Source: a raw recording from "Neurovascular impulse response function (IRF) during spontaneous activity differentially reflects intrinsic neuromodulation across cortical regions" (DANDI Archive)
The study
The authors image the dorsal cortex of awake, head-fixed mice during spontaneous activity, tracking pupil, whisking and body movement, and ask whether coupling between neuronal activity and haemodynamics depends on neuromodulation. Other mice carry a mutant control sensor or receive noradrenergic blockade.

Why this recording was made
It is one of many resting-state runs, not chosen for its content. Female Thy1-jRGECO1a mouse Thy1_302, with a cannula; window over one hemisphere, anterior up (the picture may be rotated or mirrored). Left: jRGECO1a, population neuronal calcium. Middle: GRAB-NE, norepinephrine. Right: total haemoglobin (blood volume) from reflectance. Same field in each; brighter means above that pixel's clip median, so steady levels are invisible. Single cells are not resolved. The 54 s clip from a 6000-frame, 10 Hz run has 181 frames, 0.3 s apart; in the middle and right panels one frame is interpolated between each pair of real ones. Maps are smoothed; fluorescence is haemoglobin-corrected, but vessel artefacts can remain; motion and bleaching were not corrected for this clip. No stimulus. Pupil averages 22-31% of eye diameter (largest at 18-20 s); body movement is largest at 24-26 s. Spatial scale not recorded.

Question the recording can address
How do calcium, norepinephrine and blood volume vary over space and time at rest, and how do they relate to each other and to behaviour?

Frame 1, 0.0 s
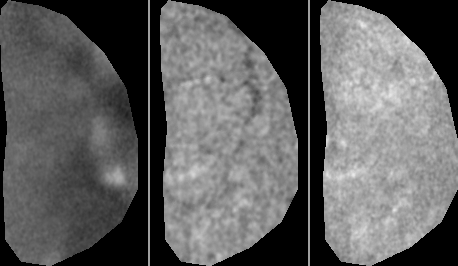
The cortex here is that of an awake mouse at rest, one hemisphere whose straight edge is probably the midline. Thy1-driven jRGECO1a reports summed calcium in excitatory neurons, much of it from superficial dendrites and axons. Locus coeruleus axons branch across the whole sheet and release norepinephrine, which GRAB-NE senses outside cells. Arterioles set blood volume: in other work, active neurons dilate them within about a second or two, whereas norepinephrine can constrict them and also changes neuronal excitability. With no stimulus, the recording asks how these two influences share control of blood volume as arousal drifts.

At this moment neuronal activity is local rather than hemisphere-wide. Two neighbouring lateral populations, probably in somatosensory cortex, hold calcium above their own median, the more posterior one most strongly, while the surrounding lateral cortex sits below its median and medial cortex is fairly even. Norepinephrine shows no matching hotspot; its map is weakly mottled, and the thin branching dark line probably follows a vessel rather than release. Blood volume is already raised across most of the hemisphere, by about 1 µM on average, most in anterior-central cortex and least along the lateral side that holds the active populations. Whatever filled the vessels therefore began before this frame and was not these two populations; if they have just fired, their own vascular response may still be coming.

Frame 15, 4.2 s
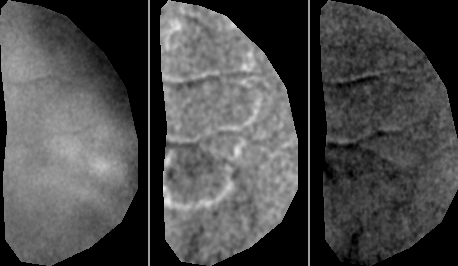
Excitatory cortex switches between patterns in under a second, too fast for blood volume to track each one. The lateral populations seen at the start give way within 0.3 s to a central one. At 2.7 s the posterior of the two is active again in the same place, together with an anterolateral focus, so distant areas, perhaps linked by cortico-cortical connections, are recruited together. By 3.6 s calcium falls across most of the sheet, sparing a lateral rim. At 4.2 s it is high across medial and posterior cortex and strongest just beside the original posterior focus, while anterolateral cortex is now low. Such alternation suggests quiet wakefulness with synchronised up and down phases.

Blood volume dips twice across the hemisphere, at 1.8 s and more deeply at 4.2 s, with a recovery between. The second dip follows the quiet phase at 3.6 s and comes too early to be a response to the activity at 4.2 s. It appears between successive samples, with paired dark and light edges along vessels, so brain movement probably contributes and constriction is not established. GRAB-NE brightens along vessels in both dips; in the tissue it rises modestly only around 1.8 to 2.4 s and has no clear change at 4.2 s, so no lasting norepinephrine surge is shown.

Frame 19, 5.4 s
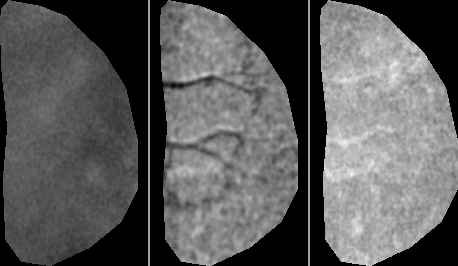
Excitatory cortex falls from a partly active state to a quiet one while blood volume recovers across the hemisphere. At 4.5 s, calcium is strongest in a posteromedial population, perhaps retrosplenial or adjoining parietal cortex, and in a posterolateral one. The focus seen at 4.2 s has faded, which suggests sequential recruitment, though 0.3 s sampling cannot establish a travelling wave. By 4.8 s both have dropped, and by 5.4 s calcium is low and nearly even, consistent with a widespread down phase.

Blood volume climbs through 4.8 s to 5.4 s, when vessels running in from the midline also stand out as raised. This lag of about a second fits delayed dilation after the earlier activity, but the rise is far broader than the calcium foci, and recovery from the movement-affected dip probably contributes.

GRAB-NE darkens along those vessels as blood volume rises, which points to residual haemoglobin absorption. Tissue between them shows no clear norepinephrine change that would explain the vascular swing.

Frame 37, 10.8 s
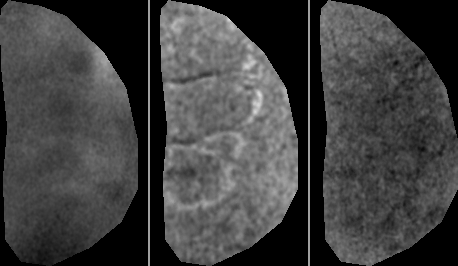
Excitatory cortex leaves the down phase through a succession of regional bursts, and blood volume now follows them locally. At 6.0 to 6.3 s a compact posterolateral population, perhaps posterior somatosensory or auditory cortex, is intensely active while anterior calcium is low. By 7.2 s the burst is over and blood volume is raised most in lateral cortex, about 0.8 µM above the hemisphere average at the burst site. Posterior cortex, probably visual, bursts at 7.8 s, and by 8.7 s activity has broadened to posteromedial and central cortex; at 9.0 s blood volume is about 1 µM above average over visual cortex and low in frontal cortex. Both sequences fit arteriole dilation about a second after firing, although the vascular change spreads wider than the calcium foci.

A smaller lateral focus at 9.9 s is followed by weak anterolateral activity at 10.8 s. Blood volume is then low hemisphere-wide, about two seconds after the broad activity peaked. Undershoot after dilation, active constriction or movement could explain this. GRAB-NE shows brief, diffuse fluctuations that reverse between samples, without a sustained surge; its vessel outlines at 10.8 s probably reflect residual absorption or motion, so norepinephrine-driven constriction is not established.

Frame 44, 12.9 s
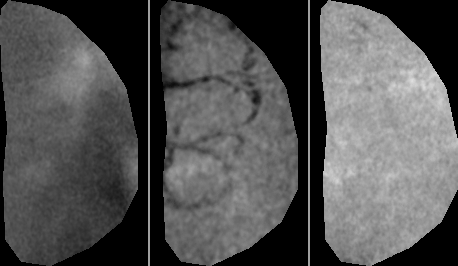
Blood volume swings from low to high across the whole hemisphere, while excitatory cortex keeps firing in local bursts. The anterolateral population strengthens at 11.1 s. At 11.4 s a compact posterolateral population fires intensely, at essentially the same site as the 6.0 to 6.3 s burst, and is silent again by 11.7 s. Activity then appears in anterior-central and small posteromedial populations. By 12.9 s it is strongest in an anterolateral band, probably sensorimotor, while lateral cortex around the burst site is below its median.

Most of the first step in blood volume, from its low at 10.8 s to near its median, is complete by the very sample in which the burst appears. The burst therefore did not start the rise. Blood volume then pauses until about 12.0 s before climbing again, and the burst site gains no lasting excess. Shared arteriolar dilation, slow vasomotion, movement or recovery from the dip are likelier; the excess along anterolateral to lateral cortex by 12.6 s could include a local response to earlier firing there.

GRAB-NE vessel outlines flip from light to dark as blood volume rises, strengthening the case for residual haemoglobin absorption. Tissue between them also dims by about 1% from 11.4 to 12.0 s and stays low, so nothing suggests norepinephrine release here.

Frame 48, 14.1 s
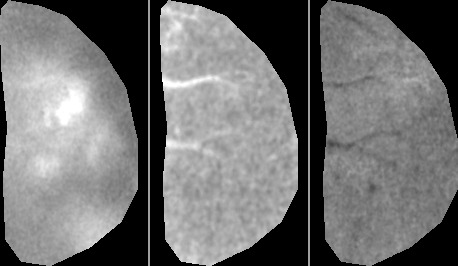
Excitatory cortex passes from a regional pattern into a strong, widespread burst while blood volume falls. At 13.2 s activity centres anteriorly, just medial and posterior to the 12.9 s band, then weakens by 13.5 s. Between 13.8 and 14.1 s calcium jumps across most of the sheet, peaking in a compact central population, probably sensorimotor, with smaller posteromedial, lateral and posterior foci. That sudden joint recruitment fits a synchronised up state.

Blood volume drops hemisphere-wide between 13.2 and 13.8 s, before the burst, so the burst cannot have caused it. The drop is fast for arteriole constriction alone, and movement may contribute. Anterolateral cortex stays relatively high, which supports a delayed local dilation after its earlier firing. Any vascular response to the new burst should follow later.

GRAB-NE rises diffusely as blood volume falls, but vessels flip from dark to bright at the same time. A norepinephrine rise with constriction is possible, though reduced haemoglobin absorption would look the same.

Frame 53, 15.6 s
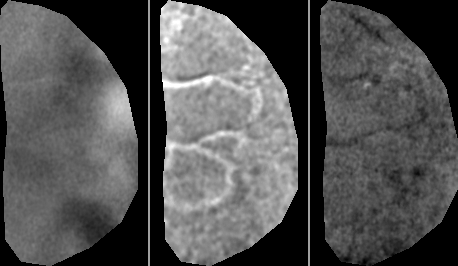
Excitatory cortex drops out of the widespread up state within about a second, then activity restarts in one lateral population. The central burst has faded by 14.7 s, leaving a brief, compact anterolateral focus that peaks at 15.0 s. At 15.3 s calcium is low across most of the sheet, deepest in posterolateral cortex, probably visual, which had been active in the burst; local inhibition or loss of recurrent drive could silence it. By 15.6 s a lateral population, probably somatosensory, fires while that posterior region stays low.

Blood volume shows no overall rise after the burst. At 15.0 s medial cortex sits slightly above the hemisphere average, as a weak delayed dilation would, but the average itself is below its median and falls a further 0.8 µM by 15.6 s. The broadest burst so far is therefore followed, about 1.5 s later, by less blood rather than more.

GRAB-NE dips at 15.0 s and rises again by 15.6 s, and finer vessel branches brighten more than the tissue. Reduced haemoglobin absorption probably explains much of this, but the tissue, especially frontally, also brightens, so norepinephrine release with constriction remains possible. A rise outlasting the blood-volume dip would support it.

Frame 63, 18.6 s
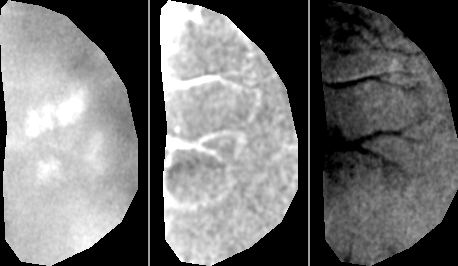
Excitatory cortex moves from shifting local bursts into a second, stronger hemisphere-wide burst as the pupil enters its widest period, so this looks like an arousal transition. The lateral population is silent by 16.2 s; posterior, probably visual, cortex is active from 16.8 to 17.7 s, and an anterolateral focus fires at 17.1 and 18.0 s. By 18.6 s calcium is high nearly everywhere, strongest in a central band, probably limb sensorimotor cortex, with smaller posteromedial and lateral foci.

GRAB-NE fades at 16.2 s while blood volume is still falling, so the earlier rise did not outlast that dip. From 18.0 s it rises again across tissue everywhere, reaching by 18.6 s its highest level so far, about 1.4% above its median, as arousal-linked norepinephrine release would predict. It is strongest along the midline and vessels, where absorption and movement could inflate it.

Blood volume recovers by 17.4 s, has fallen over frontal cortex by 18.0 s, before the burst, and then drops sharply around vessels converging on the midline. Constriction or venous emptying could contribute, but such a midline-centred loss around the largest vessels also fits brain movement.

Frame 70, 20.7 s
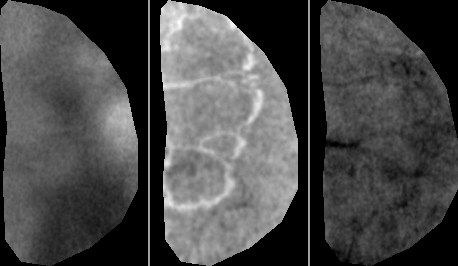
Around the widest pupil, GRAB-NE stays raised across the tissue for about two and a half seconds, the longest such rise so far, while excitatory cortex comes off its strongest burst. Calcium peaks at 18.9 s, when posteromedial and lateral populations join the central band, contracts by 19.2 s to the band's lateral part, and is weak by 20.1 s. Small anterolateral and posterolateral foci follow, and at 20.7 s a lateral population fires while posterior, probably visual, cortex falls silent.

Tissue GRAB-NE lies above its median in every sample from 18.0 to 20.4 s, including 19.2 and 19.8 s when blood volume is close to its median and residual absorption has little to explain. That duration and the pupil peak fit norepinephrine release. The reading is not secure: in the study's mutant-sensor control, in another mouse, the signal rises about as much during pupil dilation and movement, so haemodynamic or motion effects can produce this.

Blood volume shows a patch of excess, about 0.9 µM above average, over the last active site at 19.8 s; the match in place and the lag of roughly a second fit arteriole dilation driven by local firing. By 20.4 s the whole hemisphere is losing blood volume again, and GRAB-NE brightens along a looping network distinct from the vessels converging on the midline. Such loops suggest pial arteries, which form collateral loops in mice (PMC6026131).

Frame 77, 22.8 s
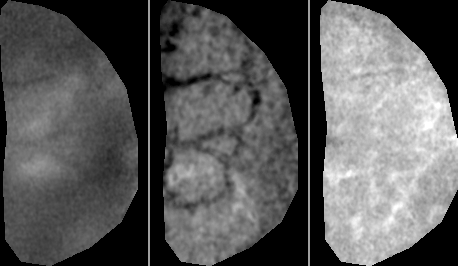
Blood volume swings from its lowest level so far to well above its median, while excitatory cortex is deeply suppressed anteriorly and switches between local populations elsewhere. The low at 21.0 to 21.6 s comes two to three seconds after the strongest burst, so a hemisphere-wide vascular loss again follows broad firing; constriction, undershoot or movement could cause it. By 22.8 s the sheet has refilled.

The looping vessels are brightest in GRAB-NE at 21.6 s and dark by 22.8 s. Their absorption clearly follows the swing, but the blood-volume map shows no matching loop-shaped loss beyond that of neighbouring tissue, so narrowing of these vessels is only a possibility. Tissue between them is low at 21.0 s, bright at 21.6 s and low again at 22.8 s; this does not simply mirror blood volume and is too brief to establish norepinephrine-driven constriction. Vessels running in from the midline are dark in both maps at 22.2 s, which points to movement or altered oxygenation.

At 21.3 s calcium drops across anterior and lateral cortex. Lateral cortex recovers by 21.6 s, but anterolateral cortex stays far below its median through 22.5 s, so a genuine local down phase is likely even if the sharp edge is partly optical. Lateral, probably somatosensory, cortex fires at 21.6 s and is quiet by 22.8 s, when blood volume is especially high there, consistent with local dilation. Calcium has by then moved to central and posteromedial populations.

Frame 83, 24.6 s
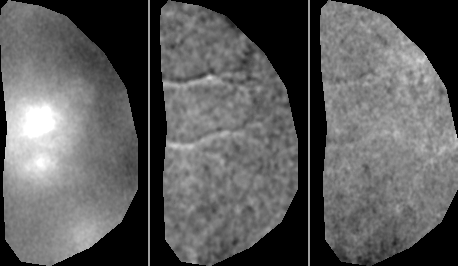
Excitatory cortex enters a strong medial burst around the onset of the largest body movement, so this is probably movement-related activity in limb sensorimotor cortex. Firing is weak at 23.1 s, then an anterolateral population peaks at 23.7 s while neighbouring lateral cortex stays low. Calcium rises broadly at 24.3 s and by 24.6 s concentrates in a large medial population, with smaller posteromedial and posterolateral foci.

Blood volume peaks at 23.4 s across the hemisphere, the highest so far, with branches entering from the lateral edge standing out above the tissue. These are probably middle cerebral artery branches, so arterial filling is a better reading here than tissue change alone. Blood volume then falls before the burst, which cannot have caused it. Anterolateral cortex keeps about 0.8 µM more than average at 24.6 s, fitting local dilation after its firing.

The dark GRAB-NE loops fade as blood volume falls, again as residual absorption predicts. Some vessels brighten in both maps, which absorption alone cannot explain; imperfect correction may contribute. Paired light-dark vessel edges at 24.6 s suggest brain movement. Tissue shows no clear norepinephrine surge yet, and any vascular response to the burst should come later.

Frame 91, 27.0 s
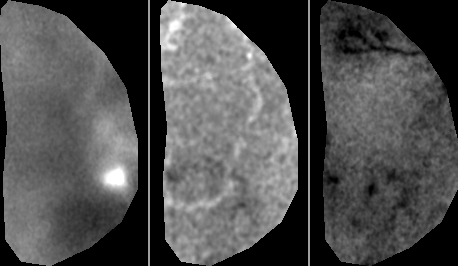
Movement-related firing is followed by the clearest local dilation so far, with a second tissue-wide rise in GRAB-NE. The medial population peaks at 24.6 to 24.9 s, and activity spreads laterally until calcium is high over most of central cortex at 25.2 s; by 26.1 s only a weak central to anterior remnant is left. Blood volume has already risen by 25.2 s. Central and medial cortex then holds about 1 µM more than the hemisphere average through 27.0 s, with a vessel there standing out, as expected if firing had dilated arterioles about a second earlier, while blood volume falls first in frontal cortex and then nearly everywhere.

GRAB-NE brightens across tissue from 25.2 s, peaks near 0.9% at 25.8 s and is largely gone by 27.0 s. It rises while blood volume is above its median, when residual absorption would darken it, so release during movement is plausible. It is smaller and shorter than the rise at the pupil peak, strongest over the cortex that gained blood and weakest laterally, so overcorrection could produce it, and paired vessel edges persist until 26.1 s.

Norepinephrine-driven constriction opposed locally by activity-driven dilation would fit the falling hemisphere and spared centre, but an undershoot around a local response would too. Calcium is broadly low at 26.7 s, then a compact posterolateral population bursts beside silent posterior cortex.

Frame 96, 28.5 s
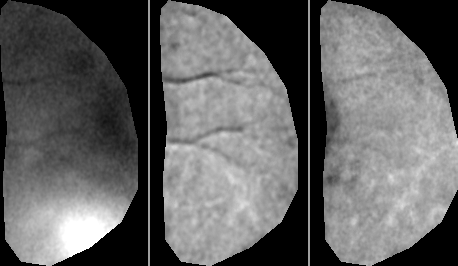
Visual cortex switches from silent to strongly active while the hemisphere refills with blood. The compact posterolateral burst collapses by 27.3 s, and a weaker, broader posterolateral activation follows at 27.6 s. Calcium first appears at the posterior margin at 27.9 s, spreads through posterior cortex by 28.2 s and becomes intense by 28.5 s, while anterior and lateral populations are low. This fits recurrent excitation recruiting a region that had just been in a down phase.

Blood volume is lowest at 27.6 s, about two and a half seconds after the broad movement-related activity, and is well on the way up by 28.2 s. The visual activity is only a few hundred milliseconds old by then and local, so it is unlikely to drive a hemisphere-wide recovery. On top of that recovery, lateral and posterolateral cortex holds nearly 0.8 µM more than average at 28.2 s, in the place and at the lag expected of dilation after the 27.0 s burst.

The GRAB-NE loops fade as volume rises, as absorption predicts, while vessels from the midline darken, perhaps veins carrying more or less oxygenated blood. Tissue signal dips at 27.6 s, then brightens with blood volume. Residual absorption would do the opposite, so norepinephrine may be raised, but overcorrection could look the same.

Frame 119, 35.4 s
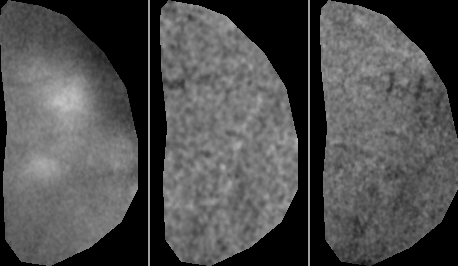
Excitatory cortex passes from posterior and posterolateral bursts, through a quiet phase, into a broad central burst during renewed body movement. The visual burst at 28.5 s gives way by 29.7 s to a band peaking posterolaterally, then to a compact posterolateral focus at 30.6 to 30.9 s while visual cortex is low. By 31.8 s firing lies in lateral, probably somatosensory, cortex, with a frontal streak. After a weak phase at 32.4 s an anterolateral focus appears, and at 33.6 to 33.9 s calcium rises across central, medial and posteromedial cortex with a posterior focus, probably movement-related sensorimotor activity. It has mostly gone by 34.2 s, and central and posteromedial foci return at 35.4 s.

Blood volume peaks hemisphere-wide at 28.8 s and is back at its median by 30.0 s. Its lateral excess at 33.0 s fits dilation after the lateral firing. It is high everywhere by 34.2 s, having begun to rise before the central burst, and low by 35.4 s, most posteriorly, so a shared vascular swing still dominates.

GRAB-NE tissue signal alternates up and down between samples from 30.0 to 31.8 s, too fast to read as release or decline; averaged over a few seconds it has returned to its median by about 30 s. Arterial-looking loops darken near the 34.2 s volume peak, then fade, again fitting absorption.

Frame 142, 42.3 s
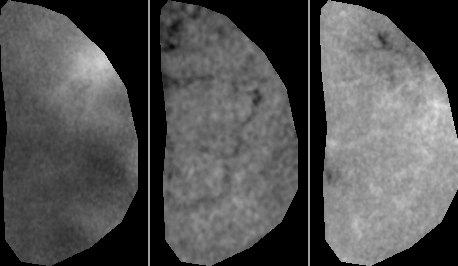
Excitatory cortex passes through a weak phase into another intense posterolateral burst, while blood volume keeps swinging hemisphere-wide. At 36.6 s an anterolateral population, a lateral edge and a posterior, probably visual, site are active, and at 36.9 s a compact focus fires just anteromedial to the recurrent posterolateral site. By 37.8 s these have faded, but blood volume shows a compact patch over the anterolateral site, about 1 µM above average, while frontal cortex beside it is still low: good evidence for delayed local dilation.

Lateral cortex fires at 39.9 s. At 41.1 s the posterolateral burst appears, slightly less extensive than that at 6.0 to 6.3 s, with a strip of lateral cortex, while anterolateral and posterior populations are low; by 42.3 s this pattern has flipped. At 42.0 s blood volume is highest along the lateral edge, about 1 µM above average near the 39.9 and 41.1 s activity, yet only about 0.3 µM above it at the burst site, so peak calcium alone does not predict local dilation.

The global swings take about a second, faster than classic 0.1 Hz vasomotion, so movement or venous pressure may contribute. GRAB-NE vessels brighten when volume is low at 37.2 s and darken at the 38.4 s peak, with the tissue dimming too; this largely mirror-image behaviour favours residual absorption over norepinephrine release.

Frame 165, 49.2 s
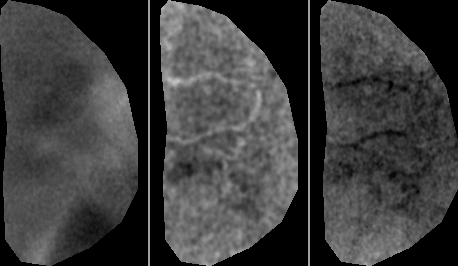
Another broad central burst is followed by a hemisphere-wide loss of blood volume. Early activity is regional: anterior-central cortex at 42.9 s, an intense posterior, probably visual, burst at 43.2 s, a posterolateral focus at 44.1 s and weak scattered firing to 46.5 s. At 47.7 s calcium rises across most of the sheet, strongest in medial-central cortex, probably limb sensorimotor, and in visual cortex, during a period of raised body movement. By 48.0 s the centre has faded while visual cortex keeps firing at the posterior margin. By 49.2 s its lateral part is silent and lateral, probably somatosensory, cortex is active.

Blood volume is near its median during the burst and falls by about 1.5 µM by 49.2 s, as it did after the earlier broad bursts. Posterior cortex keeps about 0.6 µM more than average, as expected if the visual burst drove local dilation against the shared fall.

GRAB-NE brightens across tissue and vessels at 48.0 s but is back at its median by 48.6 s and below it by 49.2 s. Norepinephrine release followed by constriction would predict this order, but a single brief sample during movement cannot establish it. Two vessels reaching the midline are low in blood volume and bright in GRAB-NE at 49.2 s; narrowing or a small displacement of the brain would both look like this.

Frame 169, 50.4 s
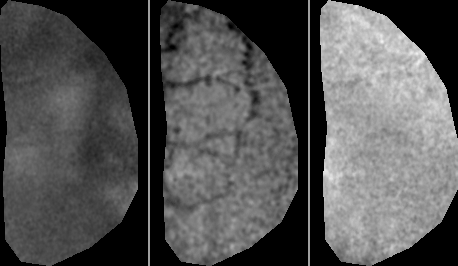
Blood volume swings back from low to high across the hemisphere within about a second, with a brief anterolateral burst early in the rise. The lateral activity of 49.2 s grows into an intense anterolateral burst at 49.5 s while posterior cortex goes low. By 49.8 s it has gone, leaving weak central, medial and posterolateral activity.

Blood volume climbs hemisphere-wide to 50.4 s. At 49.8 s anterolateral cortex holds about 0.8 µM more than average and a vessel entering from the edge beside the burst site stands out, perhaps a feeding artery. That is only 0.3 s after peak firing, so the preceding lateral activity may contribute, but the hemisphere-wide rise needs a shared cause. The two vessels reaching the midline recover later than the tissue, still low at 49.8 s and nearly level by 50.4 s.

GRAB-NE loops flip from bright to dark as blood volume rises, fitting absorption. Tissue signal is slightly above its median at 49.8 s and below it again by 50.4 s. So small and brief a change gives no support for norepinephrine driving either the fall or the refilling.

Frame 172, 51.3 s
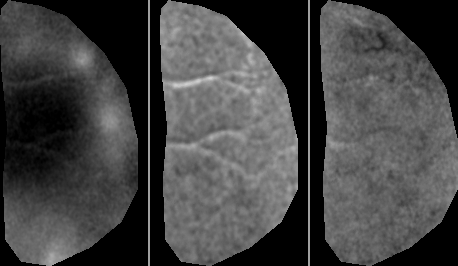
Medial and central excitatory cortex, probably including limb sensorimotor areas, drops into a deep regional down phase while lateral and posterior populations keep firing. An anterolateral population bursts at 51.0 s, alongside weaker posterolateral-central activity. By 51.3 s calcium has collapsed medially, leaving anterolateral, lateral and posterior-margin foci. The fall takes 0.3 s, fast enough to suggest abrupt loss of recurrent drive or added inhibition. Its regional shape and active surround argue against a mainly optical cause.

Blood volume is already falling at 50.7 to 51.0 s, so the silence did not start the decline. It falls most in anterior cortex, where a curved vessel loses volume, perhaps a constricting pial artery. No excess marks the anterolateral burst yet, but a local response would still be early.

GRAB-NE vessels flip from dark to bright as volume falls, as reduced absorption predicts, though paired edges at 51.0 s suggest brain movement too. Tissue brightens only modestly, mainly anteriorly where volume drops most, so norepinephrine-driven constriction is possible but not separable.

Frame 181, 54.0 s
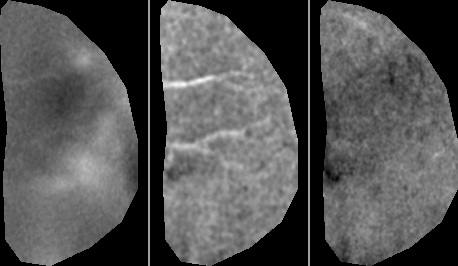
Excitatory cortex flips twice between widespread activity and silence before settling into posterolateral firing. Medial cortex refires within 0.3 s of its collapse, and at 51.6 s a lateral, probably somatosensory, band joins the rebound. By 51.9 s calcium is far below its median nearly everywhere, leaving one posterolateral focus, and by 52.2 s it recovers around that focus. Population calcium has also fallen this quickly at the end of compact bursts, so rapid up and down transitions are credible, though a shared optical contribution to the hemisphere-wide drop cannot be excluded. Firing nearly stops by 52.8 s. A small posterolateral focus at 53.1 s is followed by broader activity there and weaker anterolateral firing by 54.0 s.

Blood volume is low hemisphere-wide at 51.6 to 52.2 s, as the loops brighten in GRAB-NE. Lateral and posterolateral cortex already holds more than the average at 52.2 s, and the recovery by 52.8 s is strongest along posterolateral vessels, fitting dilation after firing there. A vessel from the lateral edge, perhaps a feeding artery, stands out by 53.1 s.

Tissue GRAB-NE is below its median at 51.6 s, when blood volume has already fallen, so norepinephrine probably did not start that fall. It is moderately raised at 52.2 and 52.8 s and low again by 53.4 s. Two samples cannot separate release from imperfect correction. The loops darken at the volume peak, then reverse as volume falls.

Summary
In this awake cortex, excitatory populations fire in brief bursts, arterioles adjust blood volume, and locus coeruleus axons supply norepinephrine that can alter both. Most calcium bursts were regional and faded within about a second, alternating with quiet phases (5.4 s, 15.3 s). Broad bursts peaked at 14.1 s, at 18.6–18.9 s with the widest pupil, at 24.6–25.2 s with the largest movement, and at 33.9 and 47.7 s, also near movement.

Blood volume did two things. Locally, an active region held more blood than the rest of the hemisphere about 0.6–1.2 s later (7.2, 9.0, 19.8, 25.8–27.0, 28.2, 37.8 s), fitting dilation driven by firing. Across the hemisphere, it swung with a period of about 3 s and was usually low about 2 s after a broad burst (16.2, 21.0–21.6, 27.6, 49.2 s). Vessel loops brightened in GRAB-NE when blood volume was low (21.6 s) and darkened when it was high (22.8 s), but the blood-volume map showed no extra loss along them, so absorption is established and narrowing is not. The longest tissue-wide GRAB-NE rise was at 18.0–20.4 s, around the pupil peak; a smaller one came with movement at 25.2–26.4 s.

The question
The movie answers partly. Calcium is regional and fast; blood volume is a shared swing with local excesses. The local link is positive (mean correlation about 0.4 after removing the hemisphere average), whereas the hemisphere averages are related negatively, blood volume trailing calcium by about 1.8 s (about −0.55). The negative relation was weak in another run from this mouse, so it is not yet general. Averaged over 2 s, GRAB-NE follows pupil size (correlation about 0.76) rather than body movement. It cannot be assigned to norepinephrine: the mutant-sensor control, in another mouse, rose as much with its pupil. In other work, activity-independent fluorescence also accounted for much of the GRAB response (PMC12119086). Changes of GRAB-NE from one 0.6 s sample to the next were mostly not sustained. Norepinephrine's role therefore stays unresolved.

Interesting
1. One compact posterolateral site bursts repeatedly (6.0, 11.4, 27.0, 30.6, 41.1 s, more weakly 44.1 and 53.1 s), with closely overlapping peaks, often beside low visual cortex. It could be a recurrent hub or spontaneous sensory reactivation. Recurrence is certain; the area's identity is not. Sensory mapping and silencing would test this.

2. Burst strength does not predict dilation. At that one site, bursts at 6.0 and 27.0 s were followed by about 0.8 µM of local excess, those at 11.4 and 41.1 s by 0.3 µM or less. Burst duration, inhibitory neurons or the phase of the global swing could matter. Burst-triggered averages matched for global volume, then optogenetic stimulation, would test it.

3. Broad firing precedes hemisphere-wide loss of blood volume. Noradrenergic constriction, vascular undershoot or movement-related pressure could cause it. In this mouse under noradrenergic blockade the roughly 3 s swings were replaced by slower drifts, but that mouse barely moved and its pupil was tiny, so stillness could explain the difference. Blockade compared at matched movement, with vessel diameter imaging, would discriminate.

